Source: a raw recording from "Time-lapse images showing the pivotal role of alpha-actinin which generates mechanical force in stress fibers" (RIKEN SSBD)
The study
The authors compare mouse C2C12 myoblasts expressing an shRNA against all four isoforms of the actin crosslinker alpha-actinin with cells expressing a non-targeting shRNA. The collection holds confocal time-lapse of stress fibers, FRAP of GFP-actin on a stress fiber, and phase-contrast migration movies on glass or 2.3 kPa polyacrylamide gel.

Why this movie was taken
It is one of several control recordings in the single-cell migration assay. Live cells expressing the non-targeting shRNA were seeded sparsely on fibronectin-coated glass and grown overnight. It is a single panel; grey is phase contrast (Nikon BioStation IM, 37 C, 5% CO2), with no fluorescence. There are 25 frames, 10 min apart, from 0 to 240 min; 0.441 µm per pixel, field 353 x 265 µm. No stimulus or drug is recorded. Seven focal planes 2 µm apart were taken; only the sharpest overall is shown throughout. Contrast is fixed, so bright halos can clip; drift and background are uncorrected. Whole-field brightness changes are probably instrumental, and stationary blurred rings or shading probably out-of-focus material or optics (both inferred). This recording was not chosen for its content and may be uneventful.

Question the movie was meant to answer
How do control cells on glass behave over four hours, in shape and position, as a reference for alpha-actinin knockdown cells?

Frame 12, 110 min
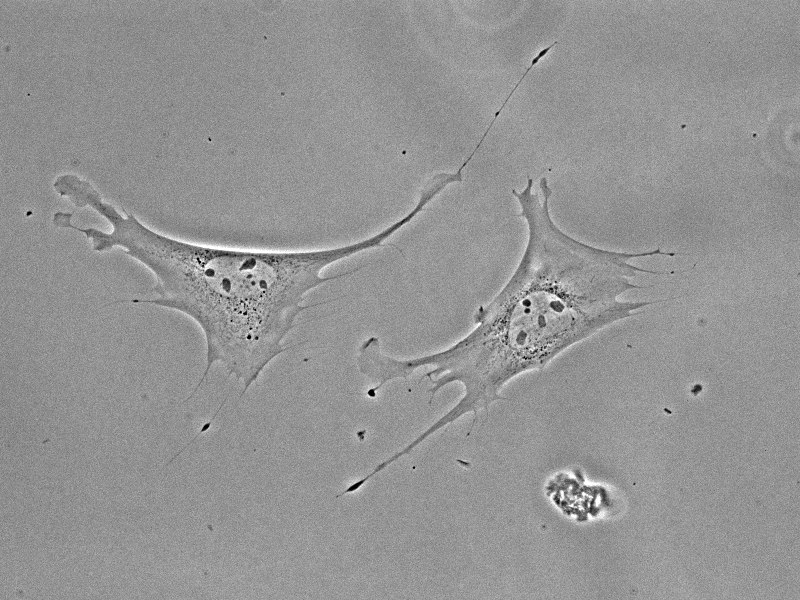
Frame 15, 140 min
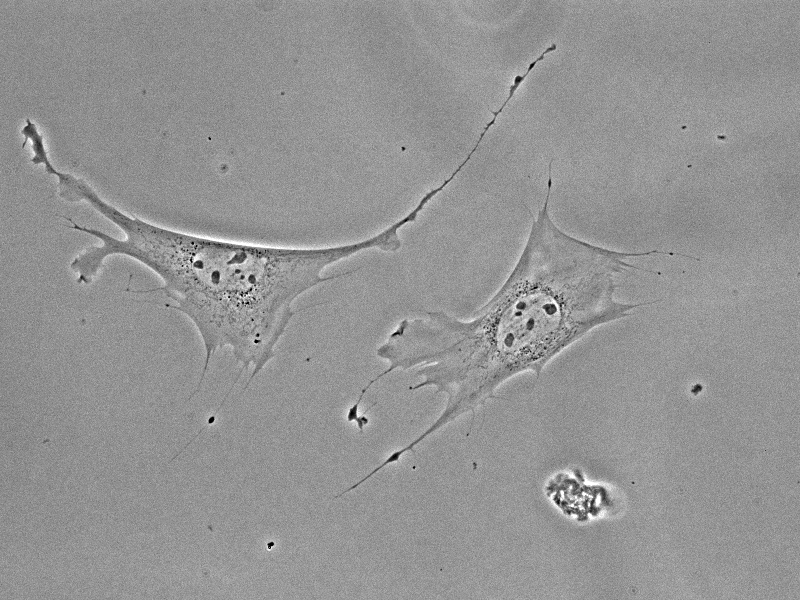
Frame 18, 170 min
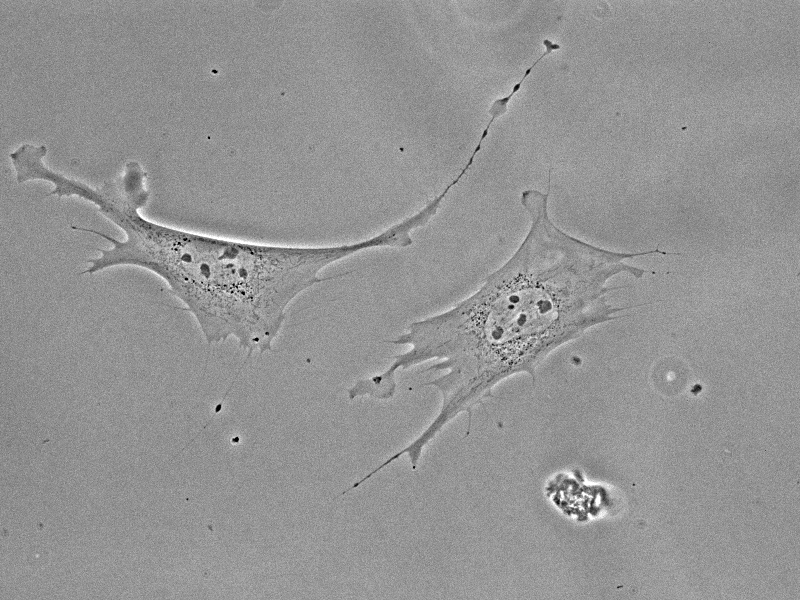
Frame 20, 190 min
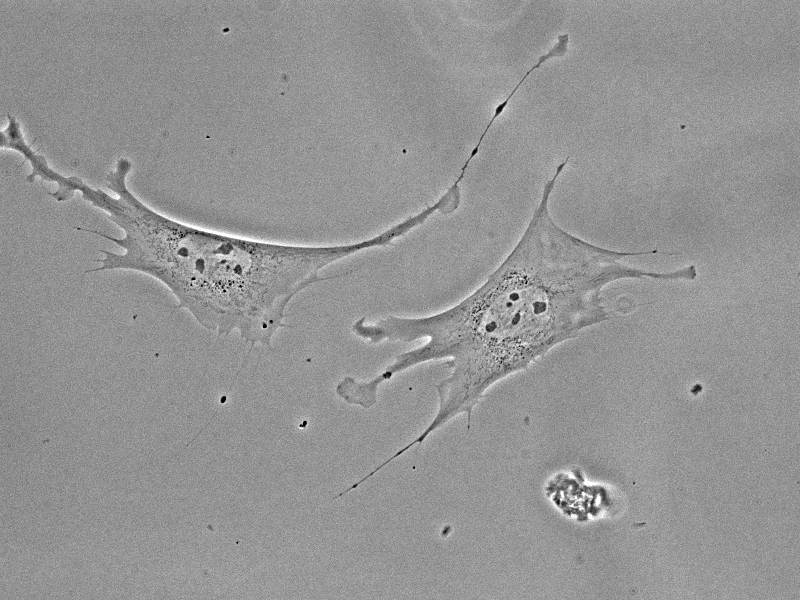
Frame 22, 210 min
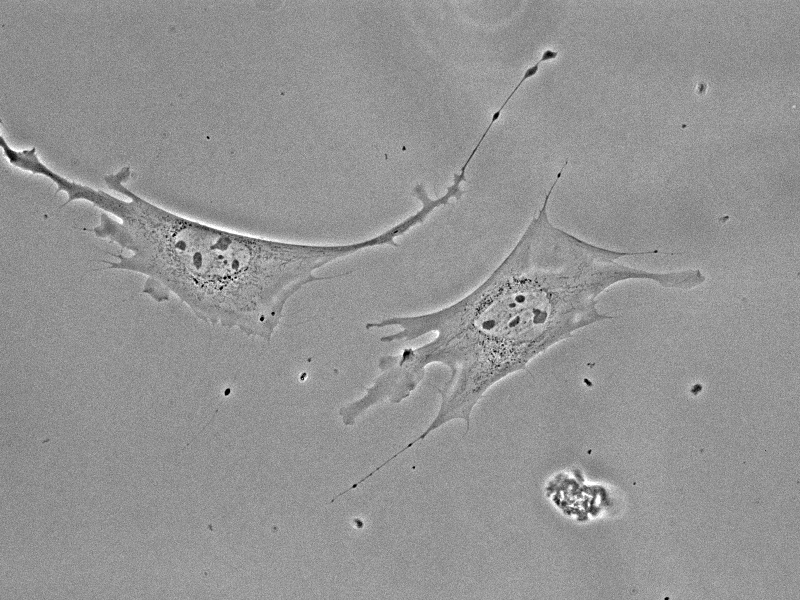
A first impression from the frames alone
Lamella-like packets recur on an anchored tail, and several appear to travel outward, away from the cell body. Seen: side lobes appear at the tail's thick base and then further out along the thread (about 110-130, 150-170 and 190-220 min), break into beads, and are followed by new lobes at the base (190, 230 min). The tail tip stays attached throughout. The apparent outward speed is about 1.4-3 µm/min if successive lobes are the same object. Known: actin waves in neurites travel outward at 2-3 µm/min. Inference: a tail that should only retract may carry repeated actin assembly or push cytoplasm toward its tip. Membrane pearling under tension or passive volume flow could look the same. With 10 min sampling the identity of each packet is unproven, and an earlier ruffle at the tail base (0-30 min) moved inward.

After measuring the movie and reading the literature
Lobes may run outward along one cell's tail
On the thin, still-attached tail of one crawling mouse muscle-precursor cell, thin membrane lobes keep appearing, and two of five that could be followed seem to travel outward toward the tip, although ten-minute sampling cannot prove that each is one moving object.

What counts against this comes first. The test that would settle it, imaging every few seconds with actin and volume labels, cannot be run on a 10-min phase-contrast movie. Of nine frame-shuffling direction tests on this tail, one gave p=0.008 (width after 100 min) and eight gave p=0.10-0.81. No other trailing tail in five opened movies shows it clearly.

A migrating cell's tail is usually thought of as something left behind: it thins, holds on and finally lets go. Here the left myoblast moves left while its long tail stays attached at the upper right for four hours. Thin, ruffle-edged lobes appear on it repeatedly, mostly near the thick base, and the thread beyond breaks into beads. That much is seen.

Five lobe episodes could be followed: two outward, one inward, one stationary, one ambiguous. In the best, from 100 min, a sheet extends along the shaft in two successive frames, is a separate lobe far out at 130 min and a set of lumps near the tip at 140 min; its edge advances at 1.1-2.7 um/min by eye. The second, 140-180 min, moves at up to 3.4 um/min and then stalls as a bead.

One measurement does not need lobes to be linked. Phase darkness of the distal thread was about 7,700-8,900 from 40 to 120 min, 13,000-15,000 after the first packet, and 15,000-18,500 after the second. A bead on the thread had not moved for 80 min before that. This favours outward delivery, but phase darkness is not mass; it had started at 11,000; and late on the dark area is only slightly larger, so rounding of beads may explain part of the rise.

Could the data handling produce it? One of seven planes is shown, the same throughout, so plane switching is excluded, though material outside that plane is unseen. The 10-min sampling could: unrelated lobes can look like one traveller. In NT 0203_3, lobes look mobile by eye but tests are null, and that process points forward.

Cause is untested. Flat ruffled shape and speed resemble neuronal actin waves, the nearest work I opened (PMC5741660, a check: base to tip, 2-3 um/min). What would be new is only the setting, a myoblast's trailing tail. Passive flow is a real rival: on a thread of an apparently anucleate fragment, beads shift without lobes. Alpha-actinin dependence cannot be judged. The source paper could not be read.

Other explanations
1. Unrelated lobes erupting and fading in place, linked by eye (about 30%). For: 8 of 9 direction tests null; stationary lobe in frames 8-9; base lobes recur near 70-90 px (frames 15, 18, 23, 25). Against: connected frames 12-14 of A; distal darkness rises timed with A and B.
2. Passive pressure or tension-driven flow, pearling (about 25%). For: beads form and shift along the thin tail of an apparently anucleate fragment in KD 0203_5, with an outward step in frames 13-15 and no lobes on the thread; late darkening with little area gain fits rounding. Against: pearling alone does not explain flat ruffled sheets; the base granule is not carried outward.
3. Focus, drift, brightness or splicing (under 3%). One focal plane throughout (metadata); debris steady and no duplicate frames.
4. Swellings left behind as the cell body leaves: does not fit A and B, which move toward the tip in laboratory coordinates.

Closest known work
Nearest, opened in passages: PMC5741660. Neuronal actin waves, growth-cone-like lamellipodia/filopodia on one or both sides of the neurite, emerge at the base and move mainly to the tip at 2-3 um/min, 2-3 per hour, and increase growth-cone volume. It says they are observed mainly in growing neurons. Same: shape, apparent speed, outward travel in A and B, recurrence. Left as new if real: a trailing tail of a migrating myoblast. Different: no actin label here, mixed directions.
PMC5372798, opened in passages: actin waves deliver material to the tip, initiation depends on neurite width; neurons only.
Not opened, abstracts only: PMC4805541, waves widen the neurite shaft; PMC6168249, actin blobs move both ways in dendrites at about 1 um/min and stall, like the mixed direction here; PMC7380942, Rac/Rho waves reach the cell rear, not lobes along an anchored tail.

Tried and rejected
Shortest-path tracing of the tip: misrouted in several frames, so a fixed median axis was used. Width near the tip was contaminated by background and a few isolated width peaks near 183-201 px persist in lobe-free frames, so even the p=0.008 width result carries some error. An off-path width threshold of 9 px did not recover A's leading edge cleanly, so chain positions remain eye readings. The same tests on NT 0203_3, where lobes are obvious by eye, were null: either the tests lack power at 10-min sampling or the eye-linked travel is not real. In the a check plot the main curve is frames 1-10, not the window of interest.

